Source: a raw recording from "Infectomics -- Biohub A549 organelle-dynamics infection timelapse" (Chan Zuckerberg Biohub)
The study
Live A549 human lung adenocarcinoma cells carrying a fluorescent organelle reporter are imaged over time by label-free and light-sheet fluorescence microscopy, uninfected or infected with Zika or dengue virus. The collection pairs organelle and infection readouts. For this marker, 12 uninfected and 12 dengue fields are listed.

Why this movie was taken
It is one field of the dengue condition (MOI 5, well C4), not chosen for what it shows. Top panel: fluorescence, green = TOMM20 (mitochondria), magenta = mCherry viral infection sensor. From general knowledge, not the record, such sensors are anchored in the endoplasmic reticulum and move into the nucleus if the viral protease cuts them. Bottom panel: label-free phase of the same field, one plane. 33 frames, 28.3 min apart, from 3.5 h to 18.58 h after infection (taking the archive's hours post perturbation as the first frame); 0.178 µm per pixel. Fluorescence is a projection that may not span the whole cell depth, shown with gamma 0.7 and fixed contrast; the brightest parts can saturate. Bleaching, drift and focus are uncorrected. Other fields of this well may show the same cells.

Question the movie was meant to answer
Over these hours, do the sensor's location and brightness, the mitochondria and the cells' shape change, and if so when and in which cells?

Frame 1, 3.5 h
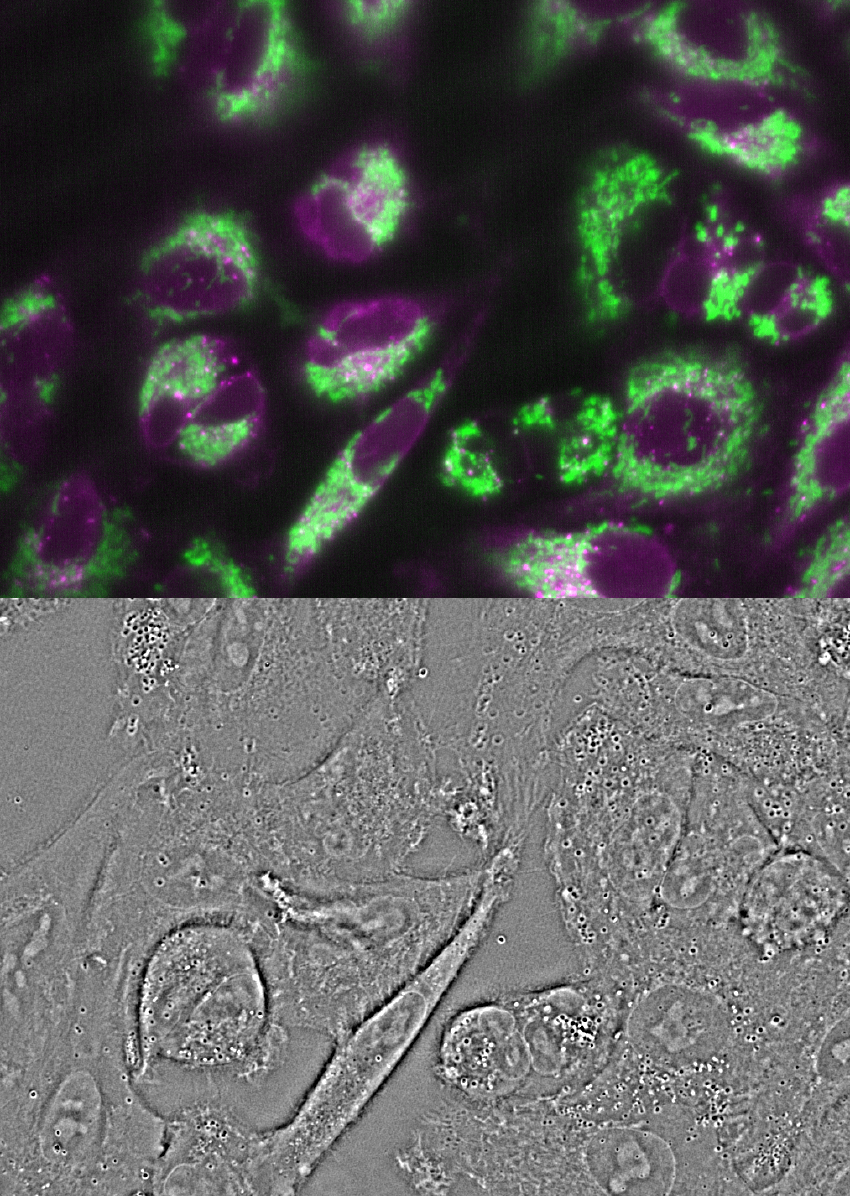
These are A549 lung epithelial cells, a line that still divides and migrates, with TOMM20, an import receptor on the outer mitochondrial membrane, marking the mitochondria. Dengue virus enters by endocytosis, and its RNA is translated at the ER into a polyprotein that the viral NS2B-3 protease helps cut. If the sensor works as such reporters usually do, that protease would release mCherry from the ER into the nucleus. The experiment can therefore relate protease activity in each cell to its mitochondria and shape.

At 3.5 h most cells are spread and look viable, with smooth nuclear outlines and distinct nucleoli in phase. Their mitochondria form dense networks packed around or to one side of the nucleus. A rounded pair of cells beside the spindle-shaped cell, and a few cells further right, instead hold coarse mitochondrial clumps; the pair may be recent daughters or stressed cells.

The sensor is uneven between cells. It lies around nuclei and in puncta, but a smooth signal already covers several nuclei, including those of the spindle cell and the large cell below it. Because little protease is expected this early, this is probably baseline leakage or ER overlying the nucleus in projection, so infection must be judged from later change within each cell.

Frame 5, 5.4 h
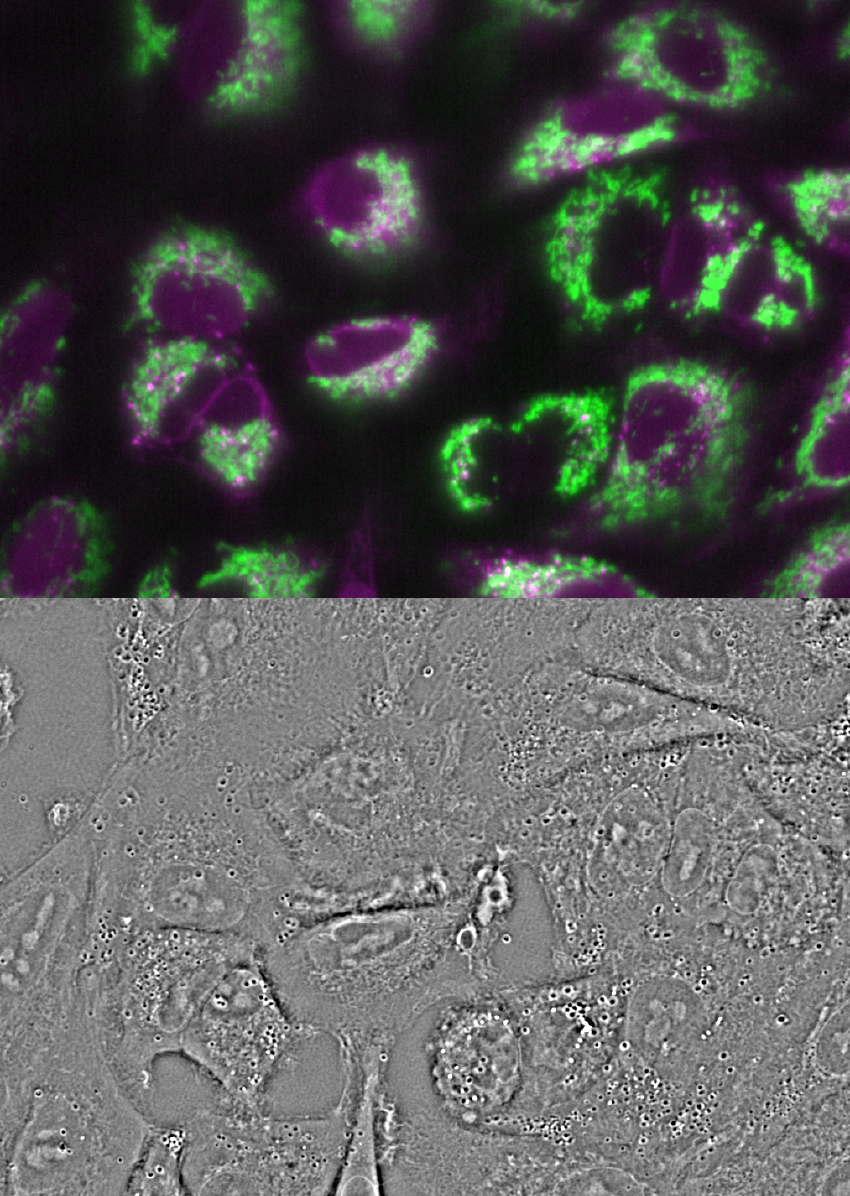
The cells are mainly moving and re-spreading, with at most a hint of a protease response. The spindle cell crawls out of the field over about an hour, body first, and by 5.4 h only its thin trailing process remains. Several compact cells flatten: the halo-edged pair left of the spindle's path spreads and becomes angular, and the rounded granular cell at the right edge flattens until its nucleus is distinct. In the coarse-mitochondria pair, the clumps loosen into arcs around the nuclei; one partner flattens while the other becomes rounder, with small surface blebs. That mixed behaviour fits re-spreading after division or handling in the first, but leaves stress open in the second; no division was seen.

In the cell above that pair, mitochondria reach out from a crescent partway around the nucleus, probably by transport along microtubules.

Most nuclei show no sensor gain, and many still appear as dark ovals outlined by sensor in the nuclear envelope, where an intact ER-anchored reporter should sit. The left-hand cell and the cell in the lower-left corner are exceptions: their interiors begin to fill, faintly but evenly. This could be the first released sensor, or simply a change in how these flat nuclei lie; persistence must decide.

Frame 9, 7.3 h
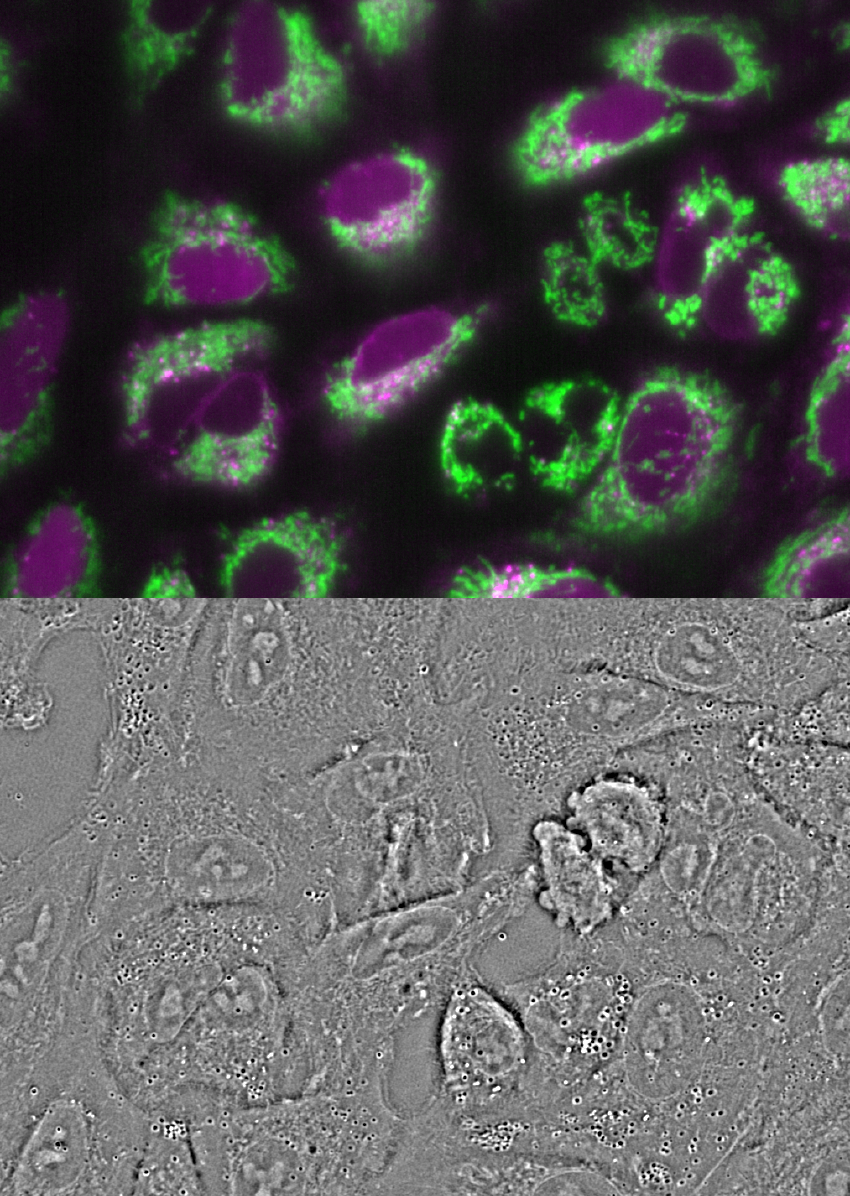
The cell whose mitochondria had wrapped around its sensor-poor nucleus divides, showing that at least this cell is still cycling. At 6.8 h it is spread with one nucleus; by 7.3 h two rounded, ruffled or blebbing daughters sit side by side, each with part of the mitochondrial network. Chromosome separation fell between frames. Mitochondria cannot be made anew, so each daughter must inherit some. Their compact form supports reading the coarse-mitochondria pair below as recent daughters: its left member narrows from round to teardrop-shaped as mitochondria close around its nucleus. The halo-edged pair flattens fully and its shared border is no longer clear.

The sensor now brightens inside several nuclei at once. The left-hand cell and the lower-left corner cell roughly double since 5.4 h, the upper-right cell gains about two thirds, and the central cell and the cell above it about a third. The halo-edged pair, the multinucleate cells at right, the dividing cell and the coarse pair stay dark inside. Early protease cleavage is the likely cause: uninfected fields keep dark nuclei over the same hours, and a similar ER-anchored reporter began entering nuclei about 8 h after dengue infection in another cell line (PMC9640912). Flattening or focus could still add to so small a gain.

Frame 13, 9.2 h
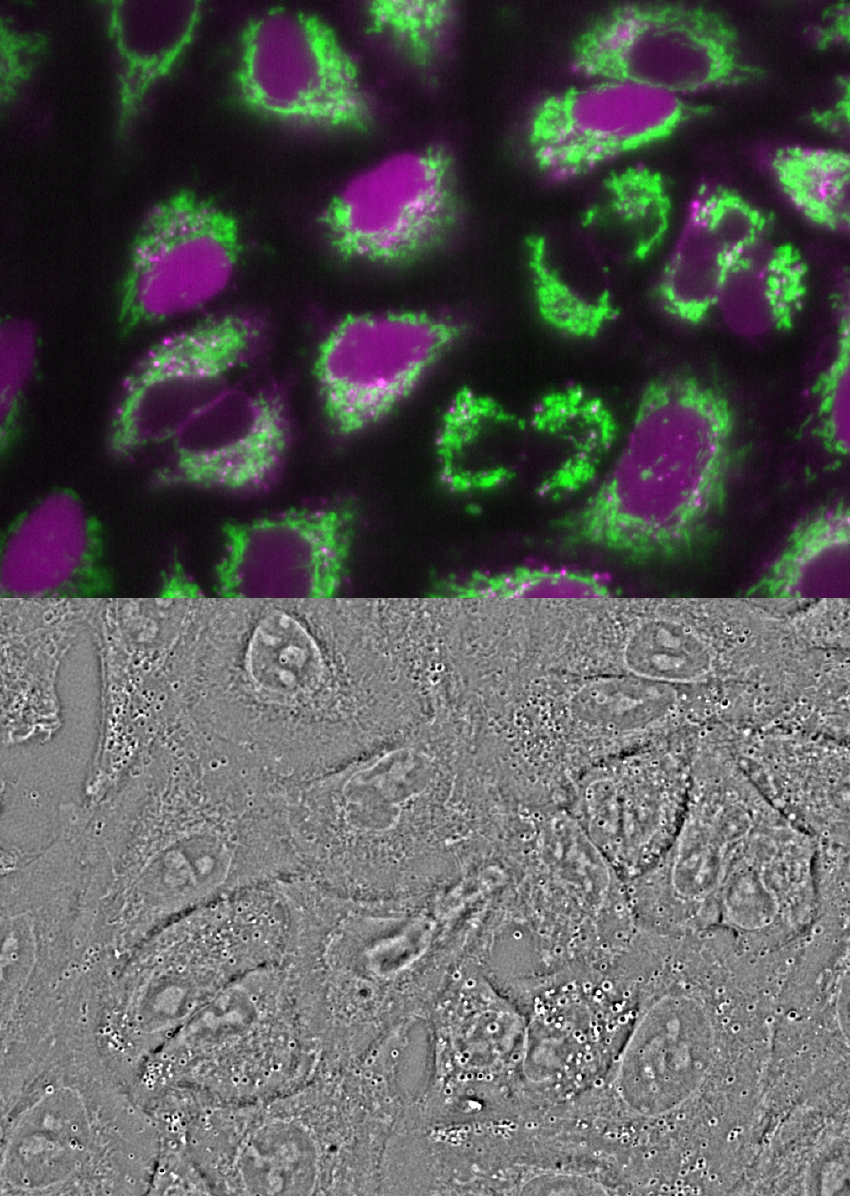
The two newborn daughters re-enter interphase: the lower one elongates by 7.7 h and flattens first, while its sister stays round until about 8.2 h, then becomes angular. Their mitochondria gather into crescents around the nuclei, on sides facing away from each other. The coarse-mitochondria pair holds similar mirror-image arcs, which strengthens the reading that they are sisters too. All four nuclei stay nearly free of sensor. The lower-left pair regains a sharp shared border from 7.7 h, so those cells had only overlapped, not fused.

The sensor's nuclear gain persists and widens. The cell above the central one, the upper-right cell, the left-hand cell and the central cell have all risen by about 40 to 80% since 7.3 h, and the large lower-right cell follows. The sensor around these nuclei is not yet clearly depleted, so the ER pool is probably still large compared with what has been released. A gain that holds through changes in nuclear shape, in cells across the whole field, and that is absent from uninfected fields, makes early protease activity the best explanation. The newborn daughters show the contrast: their nuclear envelopes are outlined by sensor around dark interiors, as for uncut reporter. The brightening cells keep spread shapes and mitochondrial networks, with no visible fragmentation or death.

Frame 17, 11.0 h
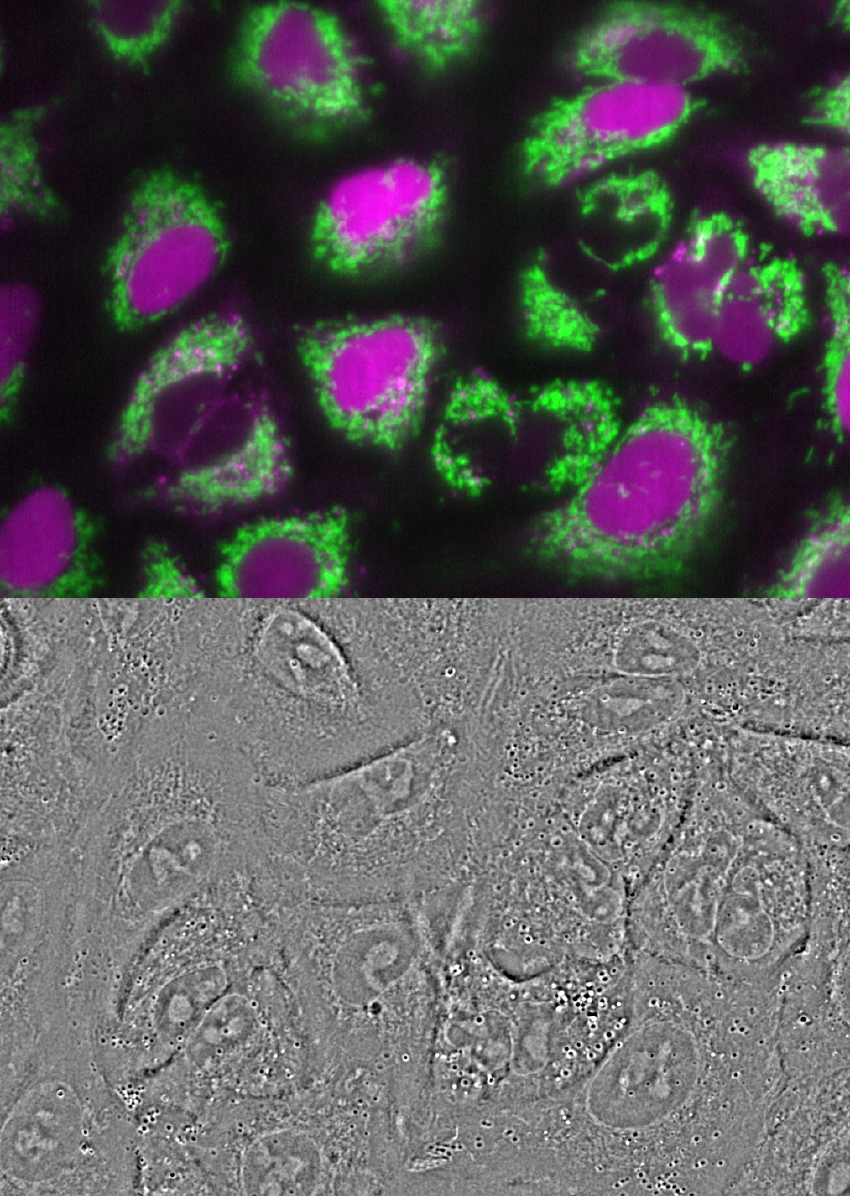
Viral protease output now climbs steeply in the leading cells and starts in new ones, judging by the infection sensor's move into nuclei. The cell above the central one leads, almost doubling its nuclear signal between 9.2 h and about 11 h; the central cell also nearly doubles, and the upper-right nucleus and the large lower-right cell gain somewhat less. The two multinucleate cells at right change in kind as well as degree: their nuclei were dark ovals with bright envelopes, and by 11.0 h the main nuclei and small side lobes are filled. The left-hand cell, which filled early, has levelled off, so cells differ in onset and in plateau, perhaps because they began with different amounts of reporter.

The lower-left pair is a useful contrast: it keeps sensor in puncta and along the nuclear envelopes and shared border, while its nuclei stay dim, so cleavage there is probably still low. In the coarse pair one nucleus shows a first, very faint filling despite little reporter. The newborn daughters remain dark inside an outlined envelope.

The brightening cells remain spread with dense mitochondrial networks, so any protease activity precedes visible mitochondrial collapse. The upper newborn daughter extends thin mitochondria nearly around its nucleus, consistent with continued interphase re-spreading.

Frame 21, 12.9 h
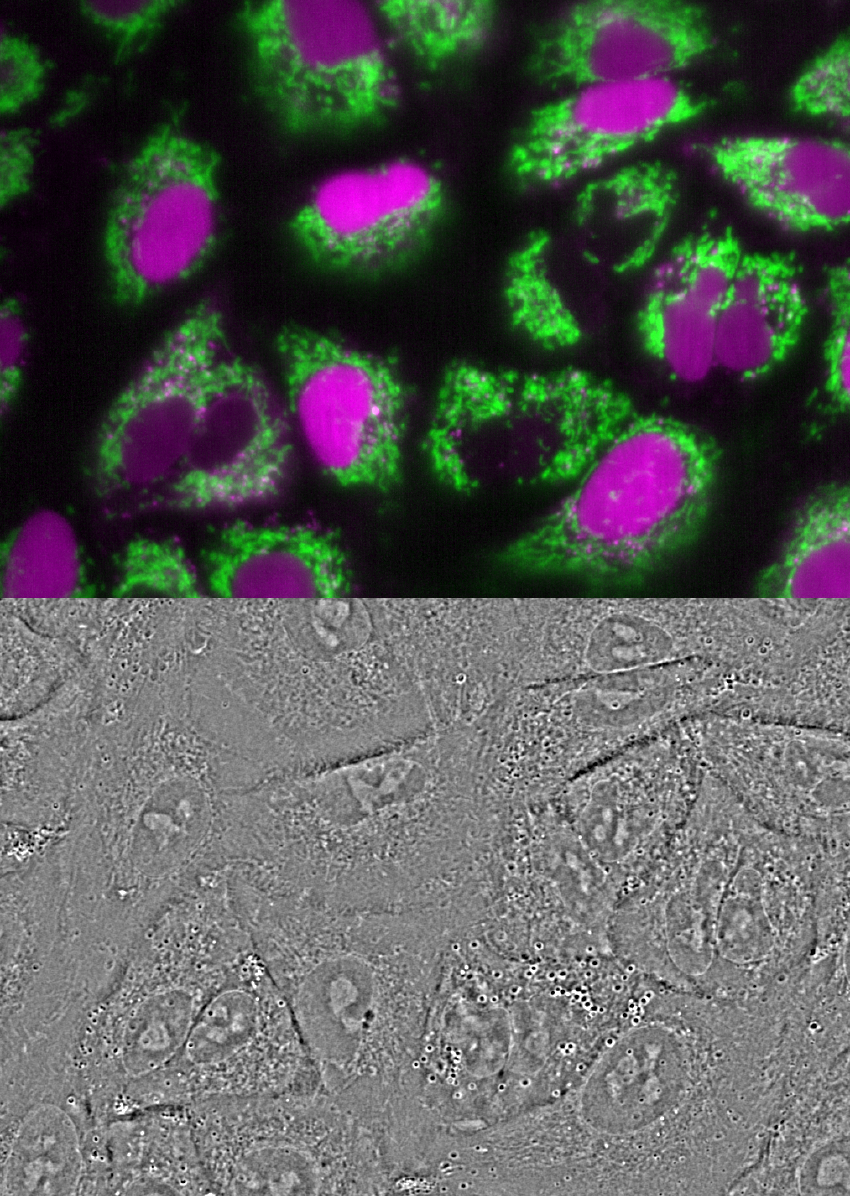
The sensor's nuclear build-up keeps spreading while the first cells level off. The large lower-right nucleus rises by about half between 11.0 and 12.9 h. The leading nucleus, by contrast, holds steady just below the display's ceiling, so its uncut reporter may be running low or release may be balanced by loss; the central nucleus also slows. Their outlines shrink by only about 5%, too little for compaction to explain the earlier rises. Around the nuclei of the leading, central and left-hand cells the diffuse sensor is now visibly weaker, as expected when the ER pool has been cut and emptied.

The lower-left pair splits: from about 12 h the left partner's nucleus begins to fill while the right partner's stays dark. Two touching cells with different nuclear levels do not share a cytoplasm, and each seems to start on its own clock. The coarse pair likewise shows one nucleus faintly brighter than the other. The newborn daughters' nuclei remain dark.

In the coarse pair, mitochondria spread from separate arcs towards a nearly continuous ring around the paired nuclei, whereas the newborn pair keeps its two crescents. The brightest cells keep dense networks and spread bodies, with no visible rounding or blebbing into death, so sensor change still precedes overt damage.

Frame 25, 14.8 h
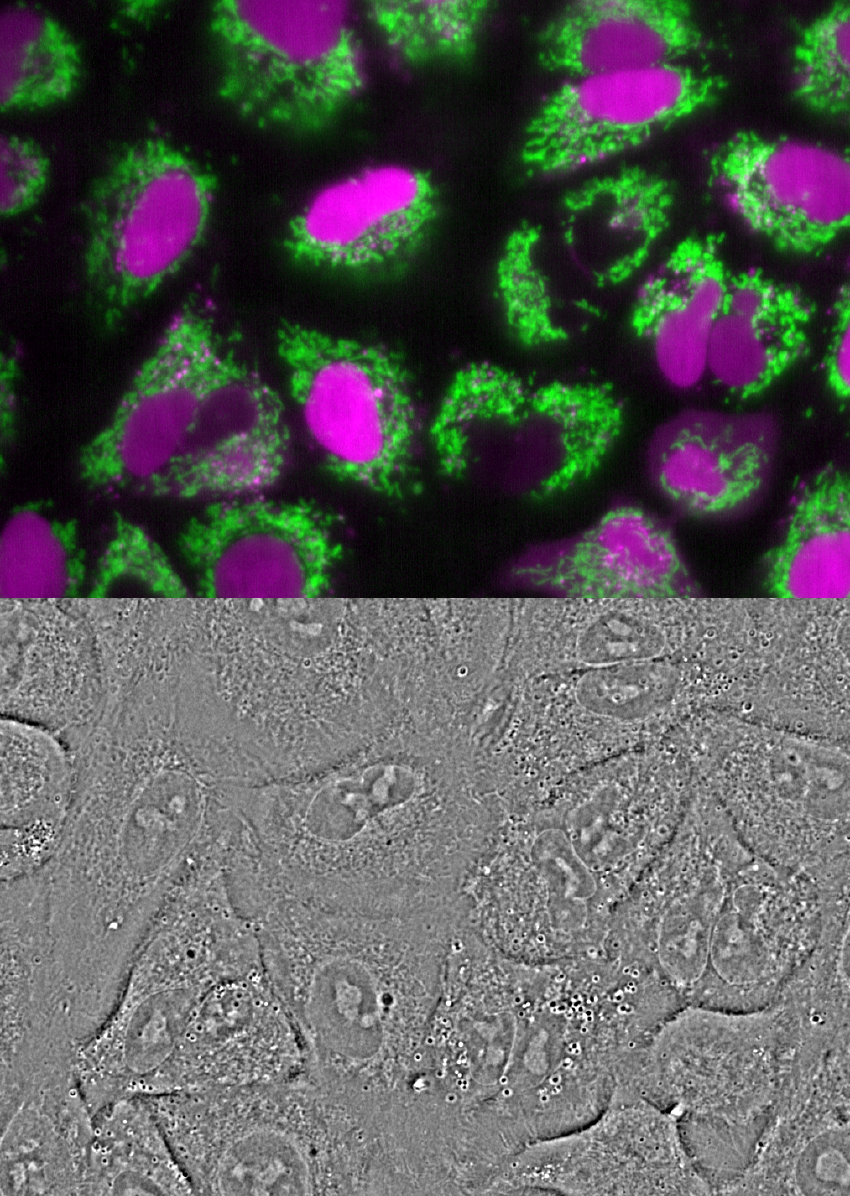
The large lower-right cell divides, although its nucleus was already rich in the infection sensor, so whatever raised that signal has not blocked mitosis. At 13.9 h the nucleus is still bright and sharply bounded. By 14.3 h the cell has contracted, leaving retraction fibres, and sensor spreads through its cytoplasm, as expected when the nuclear envelope opens and releases soluble protein. By 14.8 h two daughters lie joined at a narrow bridge, probably the late cytokinetic link. Each has mitochondria and a small nucleus regathering sensor while some remains cytoplasmic. This rapid return points to nuclear import of an already soluble form; it does not show new cleavage. Mitosis alone does not load nuclei with sensor: the daughters born earlier in this field keep dark nuclei, and so do daughters of a division in an uninfected field. The division therefore redistributes sensor that had already been released.

The left partner of the lower-left pair nearly doubles its nuclear signal while its neighbour stays dim. The left-hand nucleus holds its plateau. The central and leading nuclei stay bright with dense mitochondrial networks, the newborn daughters stay dark, and the coarse pair's nuclei are only faintly filled.

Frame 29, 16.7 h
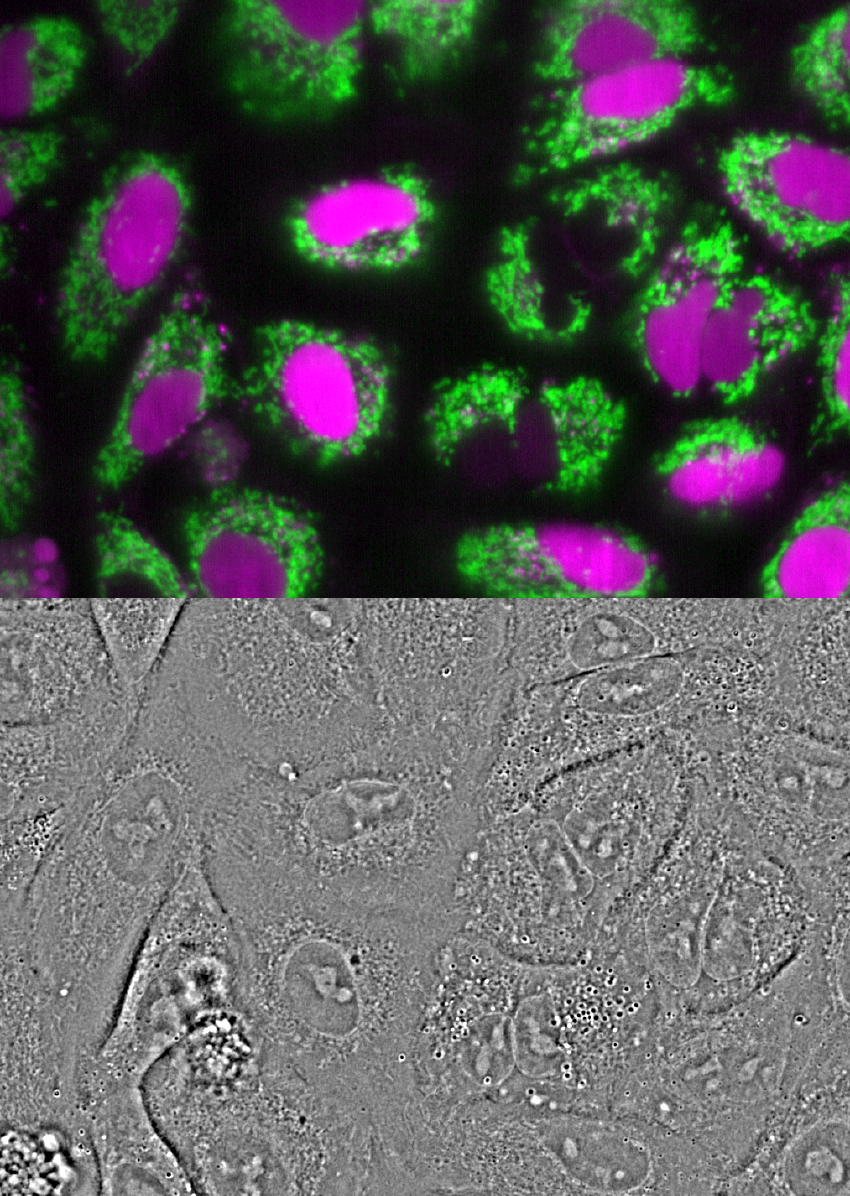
Cell death appears for the first time, in one sensor-dim and one sensor-positive cell. The right partner of the lower-left pair, whose nucleus stayed dim, is still spread at 15.3 h. By 15.8 h it has collapsed into a blebbing, granular mass, then rounds further and loses most of its TOMM20 signal, probably apoptosis. Infection may be the cause, but its sensor does not show it. The cell in the lower-left corner dies next: its smooth, moderately bright nucleus is intact at 15.8 h, and by 16.2 h a granular mass with sensor in compact round balls lies in its place. Those balls are probably fragments of the nucleus, or blebs holding sensor that escaped from it. With one death of each kind, nuclear sensor neither protects nor foretells.

The surviving left partner narrows but keeps its mitochondria and goes on filling its nucleus. The newly divided daughters clear cytoplasmic sensor into bright nuclei by 15.3 h, then flatten and spread mitochondria beside them, completing mitotic exit.

The leading nucleus becomes indented from 15.8 h, where a perinuclear region ringed by mitochondria presses against it. Dengue-remodelled ER could do this; Zika and West Nile viruses gather replication vesicles on one side of the nucleus in A549 cells (PMC13288479). An ordinary organelle cluster could too. The left-hand nucleus gains no more than the whole field brightens, and the sensor-poor pairs stay intact.

